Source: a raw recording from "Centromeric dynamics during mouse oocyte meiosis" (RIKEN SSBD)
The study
Confocal time-lapses of live mouse oocytes in meiosis, covering SUMO, PIAS ligases, Sgo2 and PP2A at centromeres, and centromeric cohesion.

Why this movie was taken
It is one of several recordings of oocytes expressing tagged SUMO1, SUMO2 or SUMO3, apparently to compare where each goes during meiosis. Here it is SUMO2 in its conjugatable (gg) form, which can be attached to target proteins; this comes from the folder name, and NG in the file name probably means mNeonGreen. No other treatment is stated. Left panel: fluorescence, a maximum projection of 10 planes 2.7 µm apart, so depth is lost. Green is tagged SUMO2, and cannot by itself separate free from attached SUMO; magenta is unnamed, probably H2B-mCherry (chromosomes). Right panel: transmitted light, middle plane only. Field 30 µm, 0.085 µm per pixel, so only part of the cell is seen. 63 frames about 10 min apart, 0 to 621.1 min; 34 are missing and black. The stage at the first frame is not recorded. Whole-field jumps are probably microscope re-centring. Images are smoothed, gamma 0.8, fixed contrast per channel; bleaching is uncorrected. The recording was not chosen for what it shows and may be uneventful.

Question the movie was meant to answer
Where is tagged SUMO2 relative to the chromosomes, and does its distribution change over time?

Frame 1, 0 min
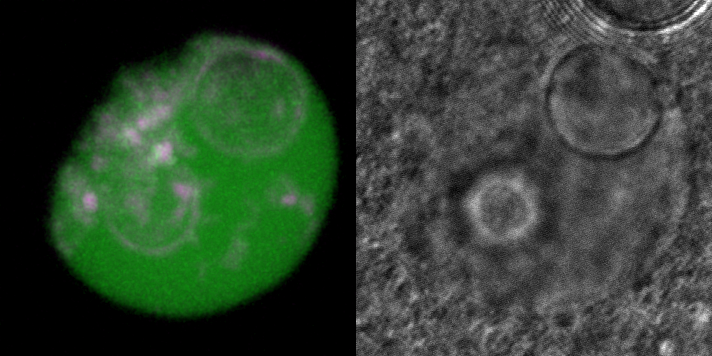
This is a fully grown or nearly grown mouse oocyte still in prophase I, with its large nucleus, the germinal vesicle, intact. Tagged SUMO2 fills the nucleoplasm and stops sharply at the nuclear boundary, leaving the cytoplasm almost dark, and transmitted light shows a smooth nucleus within granular cytoplasm. SUMO is generally concentrated in nuclei by import and by attachment to nuclear proteins, but this signal cannot separate the free and attached pools.

The nucleus holds two large nucleolus-like bodies. Chromatin, judged from the probable H2B marker, forms thin rims around both, plus compact clumps that are probably chromocentres, where pericentromeric heterochromatin gathers. This suggests chromatin partly or fully surrounding the nucleoli, though the projection blurs that judgement. SUMO2 is weaker over the larger nucleolus but locally stronger on or beside several clumps, hinting at chromatin-associated SUMO within the diffuse pool.

In other work, falling cAMP and CDK1 activation end this arrest: the envelope breaks down, chromosomes condense into bivalents, a spindle forms, and homologues separate after several hours. SUMO ligases such as PIAS proteins and SUMO proteases set which targets carry SUMO. The movie asks whether SUMO2 stays with chromosomes, perhaps at centromeres, if this nucleus opens.

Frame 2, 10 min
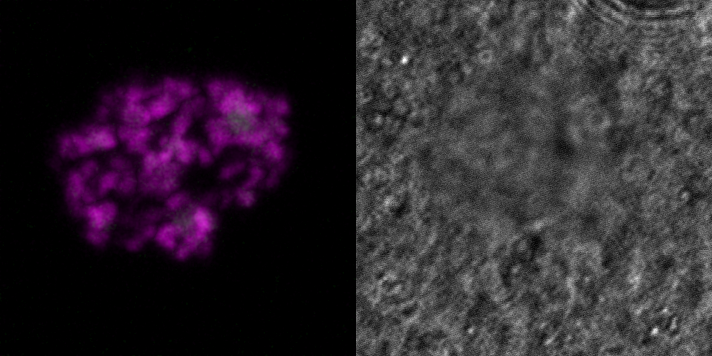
The oocyte has left prophase arrest: the germinal vesicle has broken down and its chromatin has become bright, condensed chromosomes, still crowded where the nucleus lay. Transmitted light shows neither nuclear boundary nor nucleolus-like bodies, only a smoother region that granular organelles have yet to fill. CDK1 activation probably drove envelope disassembly, nucleolar dissolution and condensation together. No spindle arrangement is evident, so this is probably early prometaphase I.

Most SUMO2 has vanished from the former nuclear space. Release into a cytoplasm some tens of times larger could dilute it below visibility; SUMO protease activity or loss of protein could also contribute. What remains is held on chromatin: two larger patches and several fainter ones lie over chromosome clusters, while the spaces between are almost dark. They may be pericentromeric chromatin or nucleolar remnants, but centromeres are unmarked.

This is a lot for 10 minutes, so an unrecorded pause between frames is possible and the speed is uncertain. The total probable H2B signal has hardly changed, so its brighter look fits compaction of the same chromatin.

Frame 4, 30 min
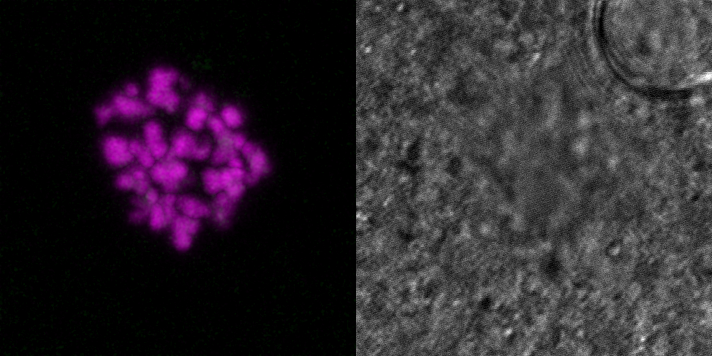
The chromosomes are condensing further and separating into individual units, consistent with prometaphase I. The tangled chromatin of the last frame has become roughly twenty compact, partly overlapping bodies. Mouse oocytes carry 20 bivalents, so most are probably single bivalents, though projection prevents a reliable count. Condensin-driven compaction probably underlies this.

The group has also drawn in, from about 19 to 15 µm across its widest axis, while the clear zone in transmitted light has shrunk. In other mouse oocytes, microtubules assembling around the chromosomes, and actin early on, gather them after envelope breakdown. Neither is labelled here, and no spindle axis or metaphase plate is visible.

A weak pool of SUMO2 now marks most of the chromosome bodies and follows their outlines, instead of the few clusters seen at 10 min. Several carry a brighter spot, and one very weak patch lies just outside the group. This fits antibody staining that finds SUMO2/3 gathering on chromatin after envelope breakdown [PMC11496499]. The signal is probably attached or tightly bound SUMO, because free protein should have dispersed. Whether the brighter spots are centromeres cannot be told without a marker.

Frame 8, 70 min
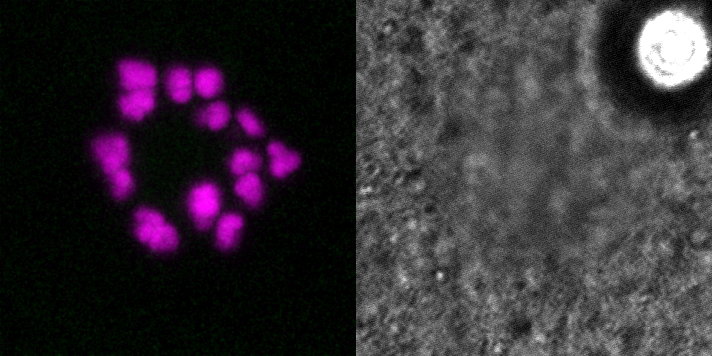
The oocyte is rearranging its chromosomes from a crowded cluster into an open ring, probably the prometaphase I belt seen nearly end-on. At 40 min chromosomes were already moving apart but some still lay centrally; by 70 min they surround an empty centre, and the group has widened from about 15 to 17 µm. A projected spherical shell would fill that centre, so a belt fits better. In other mouse oocytes, chromosomes travel along the surface of a young, spherical spindle to the rim of its future equator, forming such a belt [PMC12457643]. The broader smooth zone in transmitted light could be spindle excluding organelles, though the focus has shifted.

The chromosomes are now smoother and more compact, some two-lobed, as expected of bivalents. Fewer than 20 are resolved, probably through overlap or incomplete sampling.

SUMO2 is moving off the chromosomes. It still marked most of them at 40 min, about half as strongly as at 30; by 70 no single focus stands out. A faint diffuse pool instead fills the zone inside the ring, as bright in the empty centre as on the chromosomes and brighter than the cytoplasm outside. This probably marks the spindle region. SUMO2 could bind spindle proteins there, or simply fill space cleared of organelles. The surrounding cytoplasm has brightened too, which bleaching cannot explain; new protein or release from chromatin could.

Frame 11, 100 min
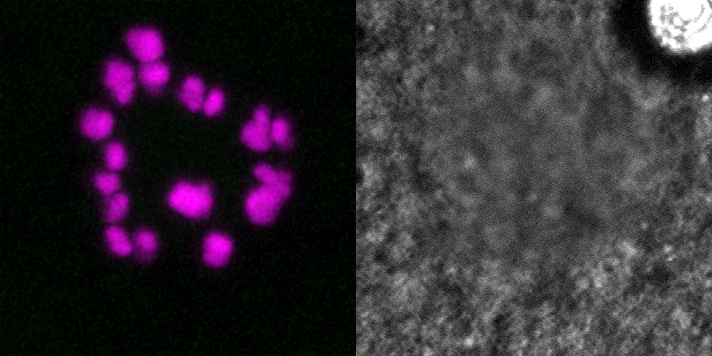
The chromosomes keep spreading outward, probably as the young spindle grows beneath the prometaphase belt. The ring now measures about 20 µm on its longest axis, up from roughly 17–18 µm, and its empty centre is wider. The smooth zone in transmitted light remains broad and roughly matches the ring, as expected if spindle microtubules keep granular organelles out, though neither is labelled. Black frames hide whether this expansion was steady.

The chromosomes are also better separated, especially in the chain along one side. I can resolve perhaps 17–19 bodies, close to the 20 bivalents expected once overlap is allowed for. A large, bright body sits well inside the ring; it may be overlapping bivalents on the near or far spindle surface, so the belt is incomplete or tilted. No metaphase plate is evident and no homologues visibly separate.

The faint SUMO2 pool has broadened with the ring and still fills its centre, brighter than the cytoplasm beyond. It therefore behaves as a spindle-region signal, whether bound there or merely filling organelle-free space. No chromosome foci stand out, so spreading brings no visible recruitment to centromeres; levels below detection remain possible.

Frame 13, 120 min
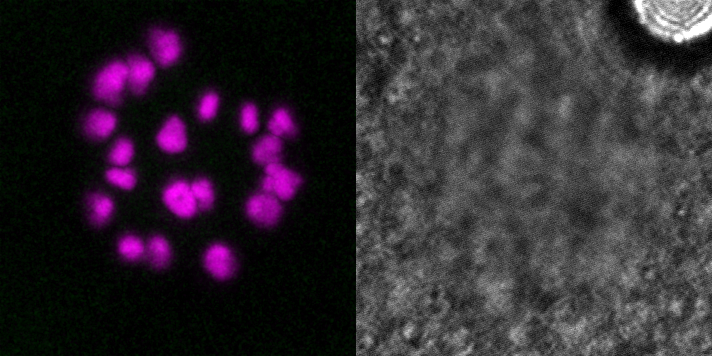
The prometaphase belt is loosening as individual bivalents change position, while its overall growth has slowed: the long axis is now about 22 µm, against roughly 21 µm by the same measure at 100 min. The bright inner body now resolves into two touching bodies, which supports overlapping bivalents. The larger has a faint dark centre, perhaps a ring bivalent seen face-on.

A further chromosome lies inside the ring, probably the larger of a pair formerly at its edge, displaced about 4 µm. It may be moving over the spindle's near or far surface or entering its interior, as bivalents do later in mouse oocytes when they congress; spindle tilt could also contribute, and projection cannot separate these. I now resolve about 19–20 bodies, fitting 20 intact bivalents, with no evident plate and no visible homologue separation.

SUMO2 remains a faint pool across the spindle region and forms no detectable foci on chromosomes, so this rearrangement occurs without visible centromeric enrichment.

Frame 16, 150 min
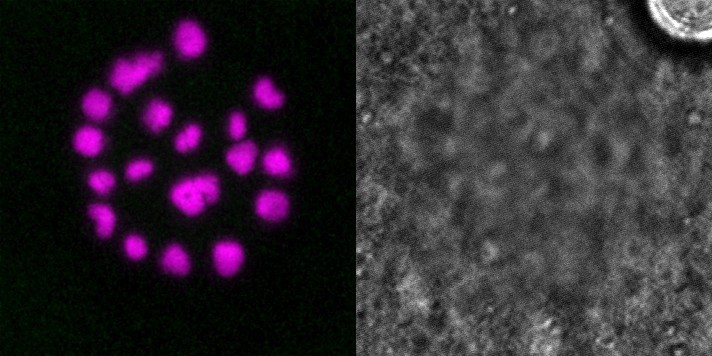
The spindle has probably stopped widening while its bivalents keep changing places: the group still spans about 22 µm, yet more chromosomes now lie inside the ring. At least three appear to have moved inward by about 2–3 µm, including a small, two-lobed one, while another inner body shifted outward. This uneven traffic suggests bivalents whose microtubule attachments are still changing, as is known from prometaphase I in other mouse oocytes, rather than coordinated congression onto a plate.

The filling centre makes a clean end-on belt less convincing; chromosomes over the spindle's near and far surfaces, interior entry or tilt could all produce it. The touching inner pair persists, and the faint dark centre of its larger member strengthens the ring-bivalent reading. Counting overlaps, I resolve about 20 bodies, so homologues are probably still joined.

SUMO2 remains without detectable chromosome foci, so the rearrangement brings no visible recruitment.

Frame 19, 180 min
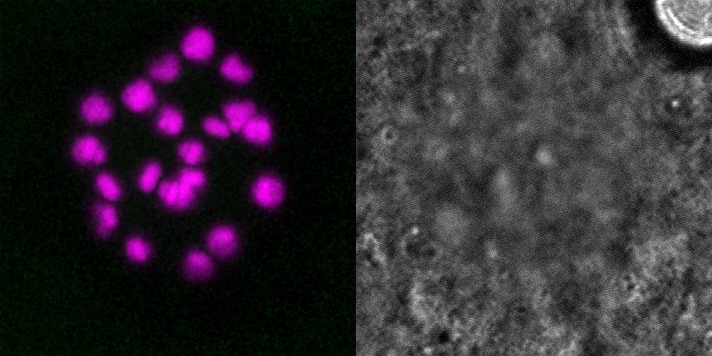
The bivalents are still trading places within a prometaphase spindle of nearly constant size: the group spans about 21–22 µm, and no plate can be recognised, though one seen end-on would be hard to tell from a filled ring. Movement remains uneven. One right-hand chromosome moved about 2 µm inward by 160 min to touch a neighbour, but the two were no longer together at 180, when it had probably joined a cluster nearer the edge; a missing frame leaves its identity uncertain. A notched bivalent travelled about 3.5 µm along the edge, partly closing a gap in the ring, while much of the opposite side shifted little. Such reversals fit attachments being made and corrected, as known in other mouse oocytes, although microtubules are unlabelled and spindle tilt could contribute.

About 20 bodies are resolved, several with clefts or lobes, fitting intact bivalents. The inner pair has reoriented and its dark centre is gone, so that no longer supports a ring bivalent strongly. SUMO2 still fills the spindle region faintly and forms no visible chromosomal foci.

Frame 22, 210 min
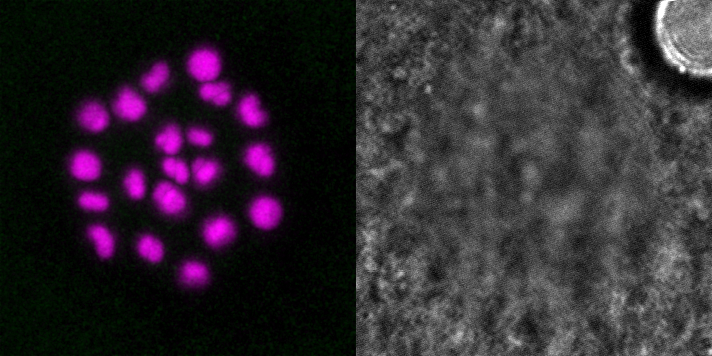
The bivalents have spaced themselves out into a more even rosette, with about 14 around the rim and six inside, and for the first time 20 bodies are resolved almost without overlap. That matches 20 intact bivalents. The touching inner pair has come apart, its members now nearly 4 µm apart, but each is still a large, clefted body and the total holds, so these are probably neighbouring bivalents parting rather than homologues separating. The cluster near the right edge has also broken up, filling gaps along the rim and probably sending one small chromosome inward; missing frames make individual paths uncertain.

The group's long axis has eased from about 21.5 to 20 µm while its width held, so the spindle, still marked by the organelle-poor zone, is not widening. Continued attachment correction and mutual spacing of chromosome arms could produce this. A loose plate seen end-on could look much the same in projection.

SUMO2 still forms a round, diffuse pool over the spindle region, now ringed by darker cytoplasm, and shows no chromosomal foci. The round outline suits a spindle seen largely end-on.

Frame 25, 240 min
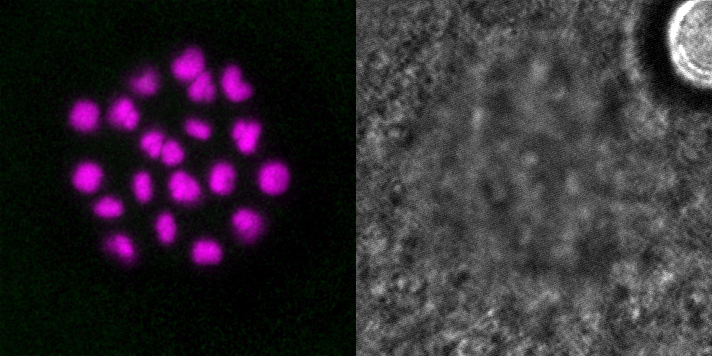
The prometaphase bivalents have largely kept their neighbours and turned together, instead of trading places as they did earlier. Nearly all those on the rim, and most inside it, have shifted counterclockwise, typically by about 10° but closer to 15–20° along one side. The round body in the nearby cytoplasm did not follow, so the spindle probably rotated about an axis close to our line of sight, although spindle tilt or a missed path between frames remains possible. Microtubule motors or cytoplasmic flow could drive such a turn; neither is labelled.

Preserved order suggests attachments are becoming more stable. The group is also rounder, about 19 µm each way, having shortened while widening slightly. This fits a broad belt or a loose plate seen end-on, without deciding between them.

Two inner bivalents now touch, but 20 bodies remain, several clearly lobed, so homologues are probably still joined. SUMO2 remains without chromosomal foci.

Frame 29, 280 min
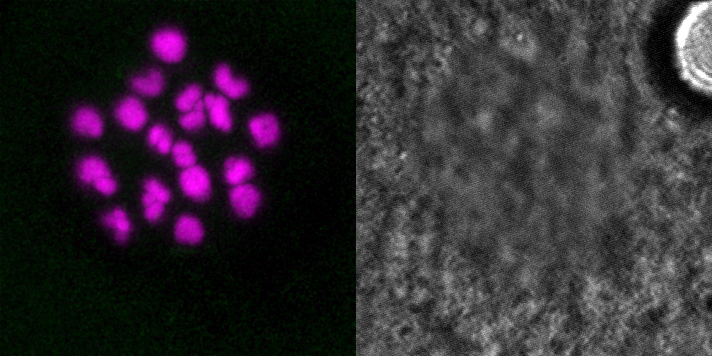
The bivalents are still repositioning within the prometaphase I spindle, now bunching into close neighbours and losing the even spacing of the rosette. Two pairs at the lower left, one at the right and one above the centre now touch or overlap. The one above the centre probably formed from bivalents about 3.5 µm apart at 240 min. Meanwhile the inner touching pair has parted slightly, and the topmost bivalent has left its neighbour.

The group still spans roughly 18–19 µm, so the spindle probably has not changed much in width. Bivalents gliding past one another at different depths, as attachments adjust, could produce this; spindle tilt could too. Turning looks uneven: the right edge shifted counterclockwise while the upper left barely turned, so the coherent rotation and stabilising attachments suggested at 240 min are not clearly sustained. The 40-minute gap leaves several identities uncertain.

Counting lobes and contacts, about 20 bodies remain, so the new pairs need not be separating homologues. SUMO2 still forms no visible chromosomal foci.

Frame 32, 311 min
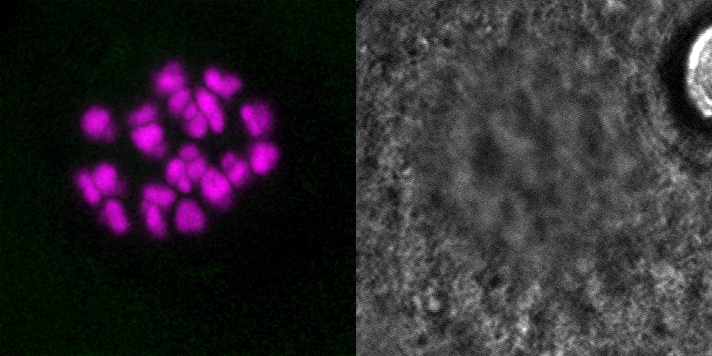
The prometaphase I spindle is probably tilting while its bivalents reorganise, because the group has narrowed along one axis instead of shrinking evenly. It measured about 18 µm each way at 280 min and 17 µm at 291, but by 311 it spans about 17 by 15 µm.

Several bivalents now look elongated in roughly the direction of shortening, notably the rod above the centre and those at the lower left. Others have a dimmer extension toward the lower right, as if partners stacked in depth were shifting out of line. A belt or loose plate turning from an end-on view would produce both changes; inward congression could also narrow the group, and pulling on homologues could add to the elongation.

The diffuse SUMO2 pool supports the tilt: its centre lay about 2 µm from the chromosomes' centre at 280 min and 3.5 µm at 311, so it now reaches past them on the upper left, as one half of a leaning spindle would. Neither microtubules nor kinetochores are labelled.

The new clefts and close contacts make counting harder, but about 20 bivalents still fit and no two sets of homologues move apart, so anaphase is not evident. SUMO2 shows no chromosomal foci.

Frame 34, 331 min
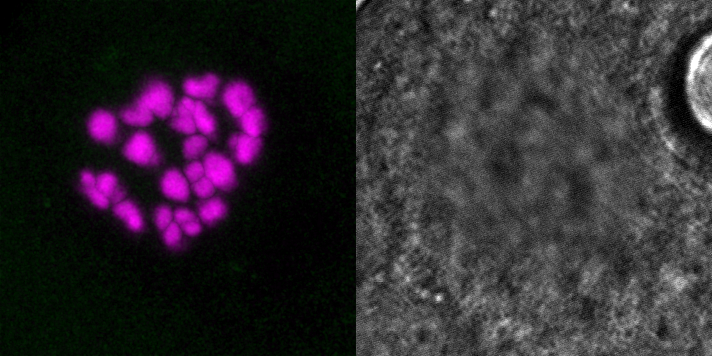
The meiosis I spindle is still turning and drawing its bivalents together, with no sign that homologues are separating. Along the right, top and bottom, most rim bivalents shifted counterclockwise by roughly 12–30°, while those at the left hardly moved. The round body beside the spindle drifted slightly the opposite way to the nearby chromosomes, so re-centring does not explain the turn. Uneven spindle rotation, tilt or bivalents sliding around it could each contribute.

The group now spans about 16 by 15 µm: its longer axis shortened while the other held. Progressive tilt alone should have narrowed the short axis further, and the SUMO2 pool, still centred about 3 µm to the upper left of the chromosomes, is displaced no more than at 311 min. The spindle has therefore probably stayed tilted while bivalents moved inward toward a tighter belt or loose plate.

Three bivalents now line up along the right rim, and the central four-lobed cluster has split into a smooth oval body and smaller lobes, whose identities are uncertain. About 20 bodies still fit. Within the diffuse spindle-region pool, SUMO2 shows no chromosomal foci.

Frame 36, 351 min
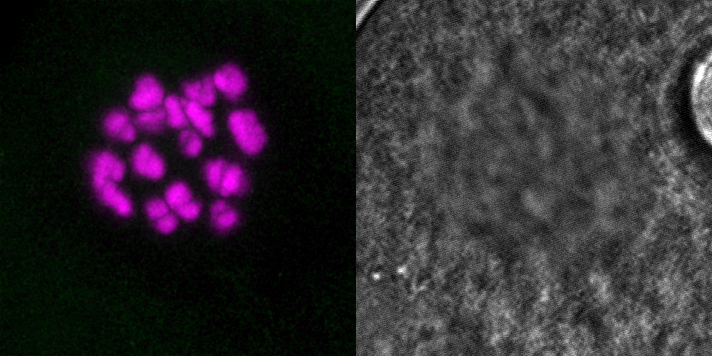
The bivalents are increasingly sharing one orientation while the meiosis I spindle keeps a nearly constant size. By 341 min many had become elongated or two-lobed along the same diagonal, including the paired rods above the centre and several bodies on the left, and most still are at 351. In other mouse oocytes, bioriented bivalents are stretched between poles along the spindle axis, so this alignment probably means more are under opposing pull and the axis lies partly in the image plane. The diffuse SUMO2 pool agrees: it still extends about 3 µm beyond the chromosomes along that same diagonal. Tilt alone could expose an orientation already present, and kinetochores are unlabelled.

The turning seen at 331 min has not continued coherently. Neighbours still regroup: two right-rim bodies now overlap as one large oval, while the central cluster has broken up and the smooth oval body probably joined those at the bottom. The group remains about 15 µm across with gaps inside, so no tight plate is evident.

Overlap hinders counting, but homologues have not formed two separating sets. SUMO2 shows no chromosomal foci.

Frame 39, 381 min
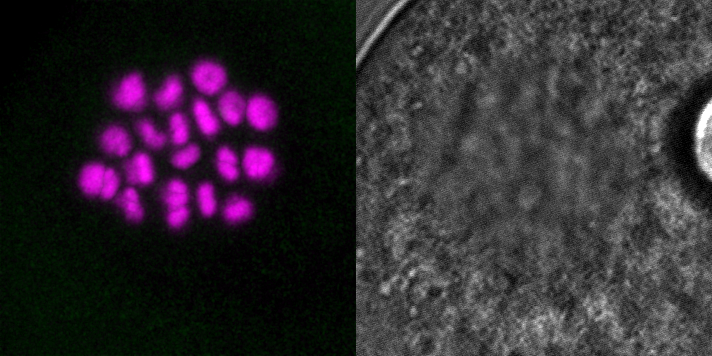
The bivalents have moved apart again within the meiosis I spindle, and no homologues visibly separate. The group has widened from about 15 to 17 µm while its height stays near 14.5 µm, so the inward drawing suggested at 331 min was not a sustained approach to a tight plate.

Most overlaps have cleared. The touching bodies at the lower right are now probably two bivalents about 2.5 µm apart, one with a transverse cleft. Counting clefts and contacts, I resolve about 20 bodies, as expected if homologues remain joined.

Several rods now lie nearly upright, about 20° steeper than the diagonal seen at 351 min, and the widening is roughly across their length. The SUMO2 pool is also better centred on the chromosomes, within about 1.6 µm instead of 3, so the spindle has probably swung part of the way back toward an end-on view. Rounder bodies may be bivalents seen from other angles, and the 30-minute gap leaves identities uncertain.

SUMO2 is beginning to return to the chromosomes: many bivalents are now slightly brighter than the spindle region between them, which they were not at 351 min, and one brighter spot sits beside a bivalent. This is faint, and could be new attachment or bound protein; its place along each bivalent is unresolved.

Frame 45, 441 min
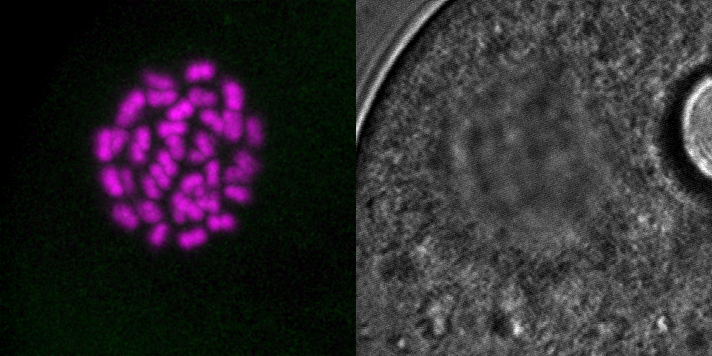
The oocyte has probably entered anaphase I: its homologues have come apart during this unseen hour. About 20 large bodies have become roughly 35–37 smaller ones, approaching the 40 chromosomes expected once every bivalent splits. Many are short and two-lobed, as expected of sister chromatids still joined. In other mouse oocytes, separase removes arm cohesin while Sgo2-PP2A protects cohesin at centromeres.

All lie within one disc of about 14 by 16 µm, with brighter bodies beside or over dimmer ones. Two chromosome sets moving apart nearly along our line of sight would look like this, superimposed by projection. Homologues falling apart without segregating could too, and no polar body is visible in the transmitted-light plane. The SUMO2 pool now forms a round disc centred within 1 µm of the chromosomes, having been offset by about 3 µm at 351 min, which supports a spindle that has turned end-on.

That pool is about twice as bright on screen as the cytoplasm farther out, and SUMO2 is modestly stronger again on many of the separated chromosomes. Other workers detect SUMO2/3 on anaphase I chromosomes by antibody [PMC11496499]. Any brief change during separation itself was missed.

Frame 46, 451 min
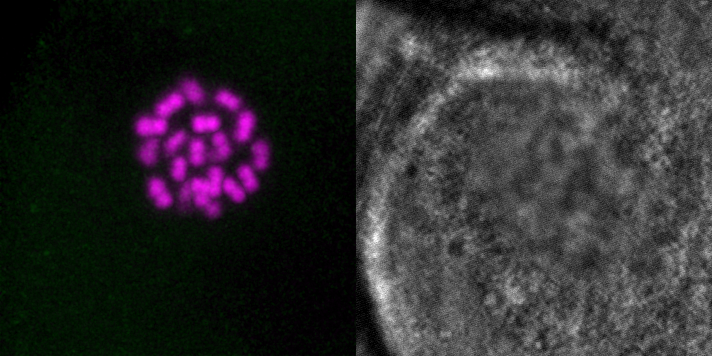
The homologues have probably segregated, and one complete set is now in view. The 35–37 bodies seen at 441 min have become about 19–21, close to the 20 chromosomes each set should contain. Each remains a short rod about 2 µm long, many two-lobed, so they are probably sister pairs still joined rather than re-formed bivalents.

This supports two sets superimposed along our line of sight at 441 min, and weakens the idea of homologues falling apart without segregating. The other set has probably left the imaged volume, through anaphase movement, a shift in focus, or both. The transmitted-light plane has changed markedly, so focus is likely involved and a polar body cannot be identified.

The remaining group spans about 12 µm, against 14 by 16 µm for the combined projection. Chromosomes converging toward a pole could contribute, as could losing a wider set from view.

SUMO2 is now clearly, though weakly, concentrated on the segregated chromosomes: it follows many of the rods and is lower in the gaps between them. SUMO2 is therefore enriched on anaphase chromosomes while sister chromatids are still joined. The signal covers much of each small rod, so it cannot be assigned to centromeres.

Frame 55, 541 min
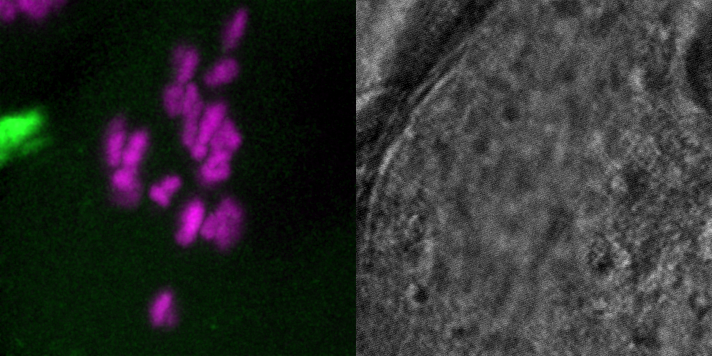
The oocyte has probably completed meiosis I and begun prometaphase II, with its retained chromosomes compacting and then dispersing. By 501 min the set had drawn into a mass about 8 by 11 µm, as expected near the end of anaphase. It had lengthened by 511, and at 541 its chromosomes are scattered over about 27 µm, one some 7 µm from its nearest neighbour. Most are rods with similar tilt, perhaps along a second-division spindle. Such wide scatter could also reflect faulty spindle assembly.

SUMO2 stays on the chromosomes through late anaphase and then leaves. It marks the set at 461 min and stands out across the compact mass at 501 and 511, brightest in several spots; by 541 the scattered chromosomes no longer stand out from the cytoplasm. DeSUMOylation or release as the second division begins could explain this, though brighter cytoplasm would hide a weak remnant.

SUMO2 also forms the brightest structure of the recording so far: a streaked body near the oocyte edge, already partly in view at 501 min. Other chromatin lies outside that edge, probably in the first polar body, which strengthens the case for segregation. The body is therefore probably the central spindle remnant or midbody; a sister recording shows a similar one lying between the two chromosome sets. Microtubules are unlabelled, and its onset is hidden by missing frames and field shifts.

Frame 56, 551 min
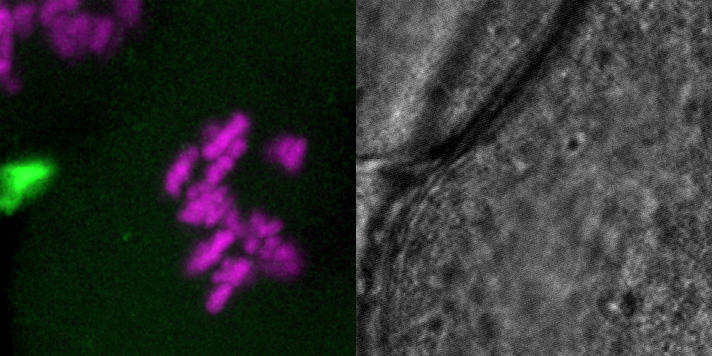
The oocyte is gathering its retained chromosomes again, probably as the second-division spindle organises during prometaphase II. The set has shortened from about 27 to 17 µm, and the isolated lower chromosome no longer stands apart. One chromosome still lies to the side, roughly 5 µm from its nearest neighbours. Many rods now share a diagonal tilt, as expected if sister chromatids are being pulled toward opposite poles. Spindle tilt could also shorten the projection, but the quick recovery weakens the faulty-assembly idea raised at 541 min. No clear plate has formed.

More polar-body chromatin has come into view, partly through a field shift, as several separate bodies. The SUMO2 body persists as a wedge tapering into the oocyte, near where transmitted light shows surface outlines converging beside the polar body. That position strengthens the midbody or spindle-remnant reading, though no marker confirms it. SUMO2 forms no detectable foci on either chromosome set.

